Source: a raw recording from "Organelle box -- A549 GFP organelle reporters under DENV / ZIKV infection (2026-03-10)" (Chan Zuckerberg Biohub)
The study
Live A549 human lung adenocarcinoma cells, each well carrying one GFP-tagged organelle marker (NPM1, H2BC21, ACTB, SLC3A2 or G3BP1), were imaged in 3D every 6 h on a spinning-disk confocal in two uninfected wells, one Dengue-infected well and one Zika-infected well per marker. The collection allows an organelle marker and label-free cell appearance to be compared across conditions over time.

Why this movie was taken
It is one field of an uninfected control (well A5) for the G3BP1 set; no virus was added. Left: GFP-tagged G3BP1, a marker for stress granules, as the archive's maximum projection, which may not span the cells' whole depth. Right: label-free phase of the same field, one plane, reconstructed from brightfield. Scale 0.353 µm per pixel. Only 4 frames, at 0, 6, 12 and 18 h after the first frame, so cells can move, divide or detach unseen between frames. Fluorescence is reduced in size and shown with gamma 0.7 and fixed contrast; the brightest parts can saturate. Bleaching, drift and focus are not corrected. The field was not chosen for what it shows and may be uneventful. Fields of one well may overlap and are not independent replicates.

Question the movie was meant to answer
Without virus, how is the G3BP1 signal distributed in the cells, and do it, cell number or cell shape change over 18 h?

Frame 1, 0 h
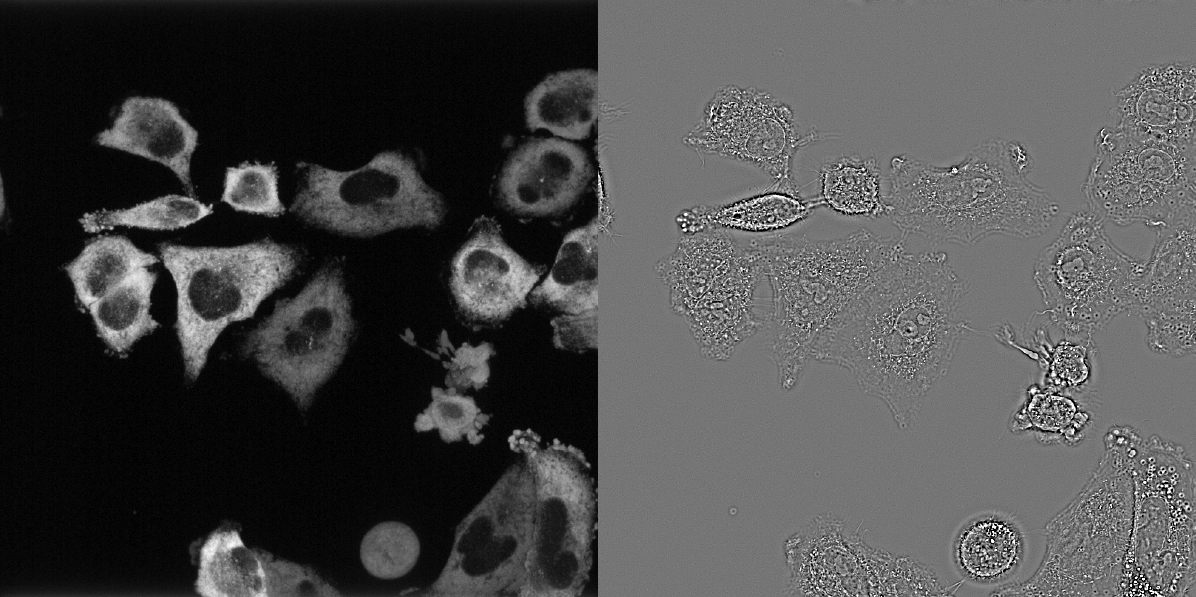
These are A549 lung carcinoma cells carrying GFP-tagged G3BP1, an RNA-binding protein that stays dispersed in the cytoplasm while translation runs normally. In other work, when stress halts initiation and ribosomes run off their mRNAs, G3BP1 binds the exposed RNA and condenses with it into stress granules. Dengue and Zika are known to interfere with this response (PMC6613768), so this virus-free field shows what resting cells do over 18 h.

At the start the cells look largely unstressed: G3BP1 fills the cytoplasm almost evenly and is depleted from the nuclei. A few cells hold small bright specks beside or over the nucleus, too few and small to indicate a general stress granule response; their identity is uncertain. Brightness varies between cells, probably through both expression level and thickness, since compact cells are among the brighter ones.

The culture is sparse, with cells covering about 30% of the field, most of them flat and spread. One cell is a smooth sphere about 21 µm across, with G3BP1 throughout except a thin, faintly darker bar near its middle. That fits mitosis after nuclear envelope breakdown, the bar being where a metaphase plate seen edge-on would exclude G3BP1, though chromosomes are unlabelled. Two touching cells are shrunken, with lobed, ragged edges and high phase contrast; they may be retracting, dying or blebbing just after division, and their G3BP1 also remains without obvious granules.

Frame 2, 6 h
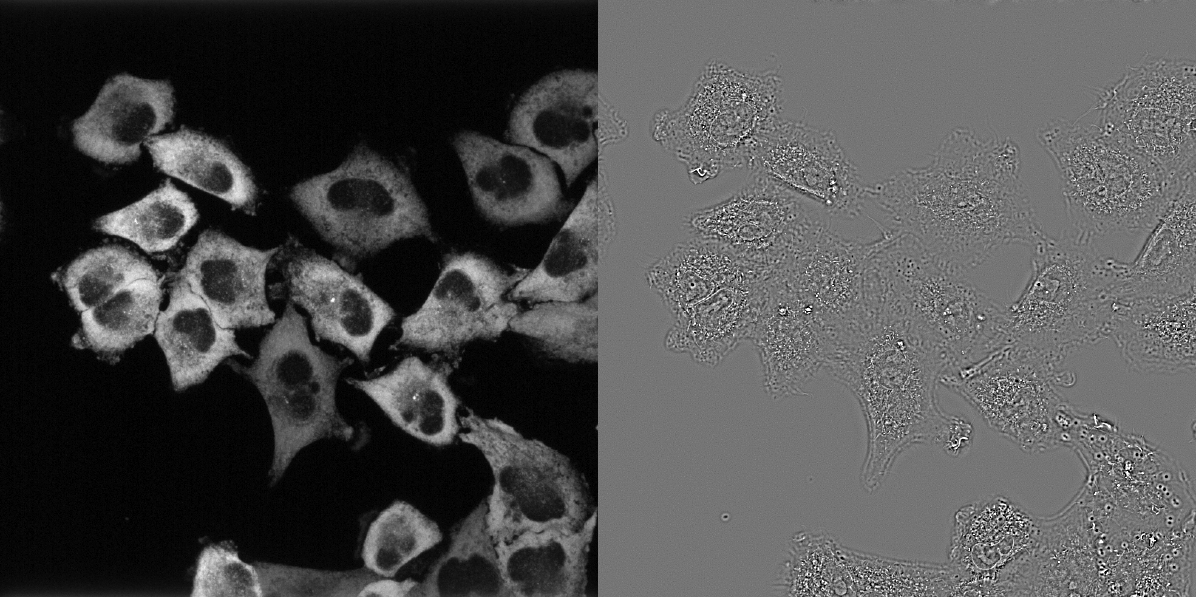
The culture keeps growing and spreading without mounting a stress granule response: G3BP1 still fills the cytoplasm diffusely and stays low in the nuclei, as expected if translation continues. Cells now cover nearly 40% of the field, up from about 30%.

The spherical cell is gone, and a compact cell with a re-formed dark nucleus lies at its site beside another at the field edge, consistent with completed mitosis. The broad triangular cell appears replaced by two smaller cells sharing a tight border, probably daughters, though a 6 h gap prevents proof. Two compact, bright cells near the left-hand pair, one square and one spindle-shaped with a beaded tail, have flattened; the square one has nearly doubled its footprint, so part of the spreading is attachment rather than division.

Neither ragged cell is recognisable, little debris remains, and two flat cells have appeared nearby. They may be the ragged cells re-spread, perhaps as daughters after blebbing; death and detachment with immigration remain possible.

Both newcomers carry one or a few bright specks beside the nucleus, and the dim neighbour retains its fainter ones. So few puncta, at one perinuclear site, suggest local accumulation or autofluorescent material rather than cytoplasm-wide stress granules.

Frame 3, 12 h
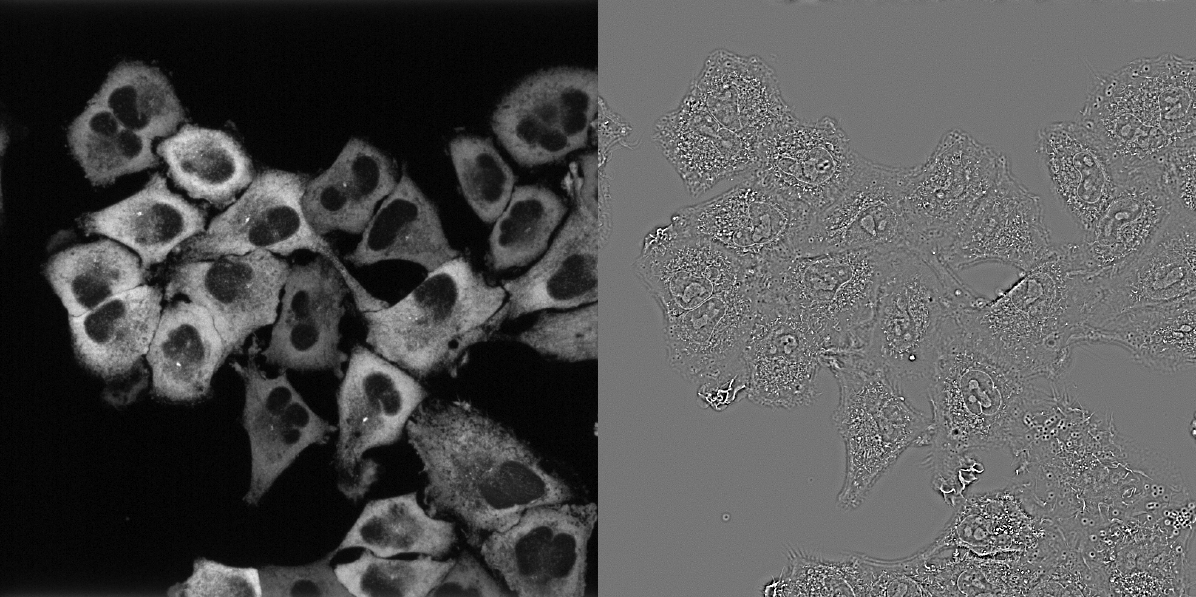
The culture is still proliferating and rearranging, with no stress granule response: G3BP1 remains diffuse in the cytoplasm and excluded from nuclei. Three sites that each held one cell now hold an adjacent pair of smaller cells, and in the broad, dim and rounded-triangular predecessors alike the pair has a similarly low G3BP1 level. That supports division, because daughters would share the parental protein pool; the divisions themselves went unseen.

A fourth site is probably related. The cell at the outer tip of the group had one nucleus and now spans about 1,270 µm², up from 880, with two nuclei face to face. Its G3BP1 is dimmer but spread over more area. It is either a pair of daughters still closely joined or one binucleate cell.

G3BP1-free compartments are not a safe count of nuclei: two of those at this tip share one outline in phase, so they are probably lobes of one nucleus. The several compartments in both probable daughters of the dim cell, which that cell also showed, are probably lobes too, though DNA is unlabelled.

A bright cell now trails a long process across the central gap; it is probably the speck-bearing cell that was beside the dim one, having migrated with its tail still attached.

Specks remain one or a few per cell beside the nucleus, now clear in more cells. Their repeated site favours a local perinuclear accumulation over stress granules, but their identity remains unresolved.

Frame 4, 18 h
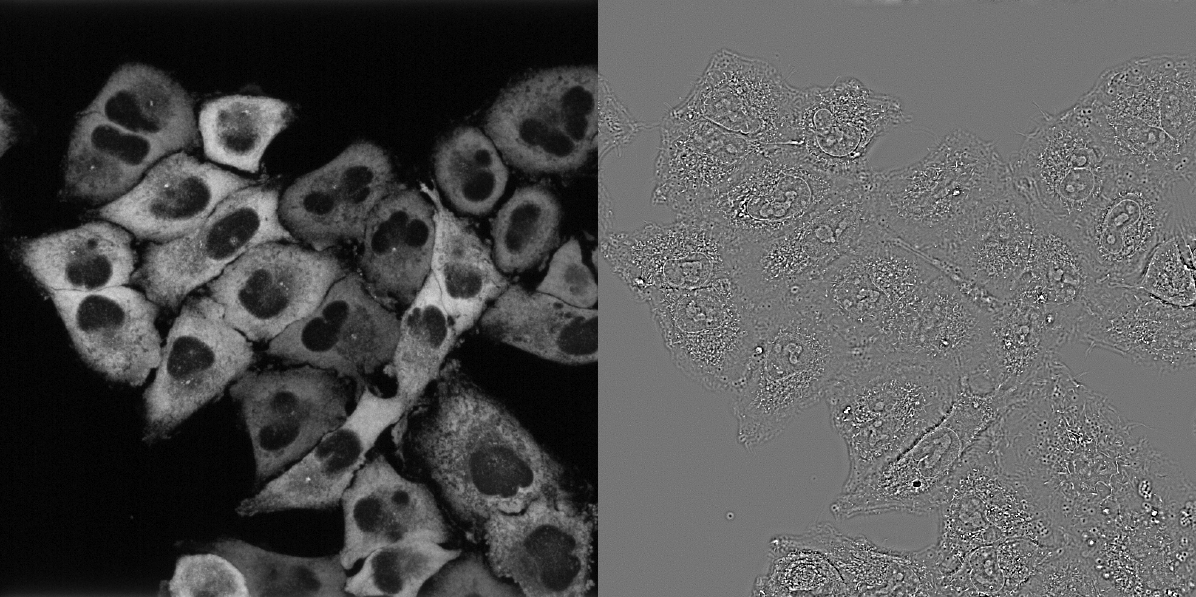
The virus-free culture ends without a visible stress granule response: G3BP1 stays diffuse in the cytoplasm and low in nuclei, suggesting that translation was not broadly halted. The specks remain few and perinuclear. In one dim cell a speck sits in the notch of the nucleus, where a centrosome might lie, and at the outer tip of the group each of the two facing nuclei has its own speck, as two daughters would, but the specks' identity is unknown.

Growth probably continues. Where one broad bright cell stood, two narrow, similarly bright cells now share a border, probably daughters. Elsewhere cell number is nearly steady, and the cells mainly spread and rearrange, now covering about 55% of the field. The trailing cell's process no longer shows in the G3BP1 signal, but phase still has a thin strand running from that cell's tip close to the old track, so the tail may have thinned or been left behind rather than fully withdrawn. A compact speck-bearing cell, recognisable by its notched nucleus, has stretched into a long spindle between its neighbours. Cells have nearly closed the central gap, while open substrate remains outside the group.

Nuclear outlines change within these hours: one dim daughter's separate compartments now look joined, and a nearby cell's smooth nucleus appears to have become three-lobed. Flexible, lobed nuclei viewed from changing angles fit, though unseen cell exchange is possible.

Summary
G3BP1 binds RNA and, in other work, condenses with untranslated mRNA into stress granules when initiation stalls. In these uninfected A549 cells it stayed diffuse in the cytoplasm and low in nuclei from 0 to 18 h, so no general stress granule response was visible; ongoing translation is inferred, not measured. At 0 h the culture was sparse, with one probable mitotic sphere, holding a faint bar like a metaphase plate, and two ragged cells. By 6 h the sphere had given way to compact interphase cells, a broad triangular cell appeared replaced by two, compact cells had flattened, and flat cells lay near the vanished ragged ones. By 12 h three more sites each held a pair in place of one cell, a fourth cell had become binucleate or two, and a bright cell trailed a long process. By 18 h another pair had appeared, the process had left the G3BP1 signal though a phase strand remained near its track, and neighbours had nearly closed the central gap. Divisions were inferred from replacement and matching G3BP1 levels, because none was followed through.

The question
Partly answered. All four frames show diffuse cytoplasmic G3BP1, with only one or a few perinuclear specks in some cells. Bright spots do not increase over time here, whereas in a Zika-infected field shown with the same contrast scattered cytoplasmic puncta are obvious from 6 h, so a response of that kind would have been seen. Brightness differs between cells; the mean over cell area falls only about 7%, and bleaching and cell thickness prevent firm claims about protein amount. Visible cell number, leaving out slivers at the field edge, is roughly 20, 23, 28 and 28, probably rising through division, although cells entering or leaving may contribute. Cell-covered area rises steadily from about 31% to 55%, so spreading continues after the count levels off. Comparing 0 and 18 h, compact, spherical and ragged cells give way to mostly flat cells sharing borders. Granules that formed and dissolved within a 6 h gap, or lay outside the projection, would be missed. One field cannot establish a baseline, though two other uninfected fields, one from the second well, look alike.

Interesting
1. Perinuclear specks recur from 0 to 18 h and also appear in the other uninfected fields. They could be centrosome-associated G3BP1, small condensates or autofluorescent lysosomes. Often one lies beside each nucleus or in its notch, which hints at the centrosome (low confidence). Untagged cells, pericentrin, LAMP1 and poly(A) RNA staining, plus cycloheximide, which dissolves stress granules (PMC4117795), would separate these.

2. Many nuclei look lobed, here and in other uninfected fields. The cell at the outer tip of the group has one nucleus at 0 and 6 h and two facing ones at 12 and 18 h, each with its own speck by 18 h, while its footprint grows from about 710 to 1,660 µm². Division with the daughters still joined, or failed cytokinesis, fits better than deformation of one nucleus (moderate confidence); cell exchange is possible. DNA, lamin and membrane labels imaged every few minutes would decide.

3. The large flat cells in one corner have mottled G3BP1 from 6 h and many phase-visible vesicles, with thread-like structures at 12 and 18 h. The mottling did not consistently coincide with the vesicles, so what excludes G3BP1 is open: organelles such as mitochondria, lipid droplets or endolysosomes, perhaps in older or senescent cells (speculative). Mitochondrial and lipid dyes, LAMP1 and senescence-associated β-galactosidase would test this.

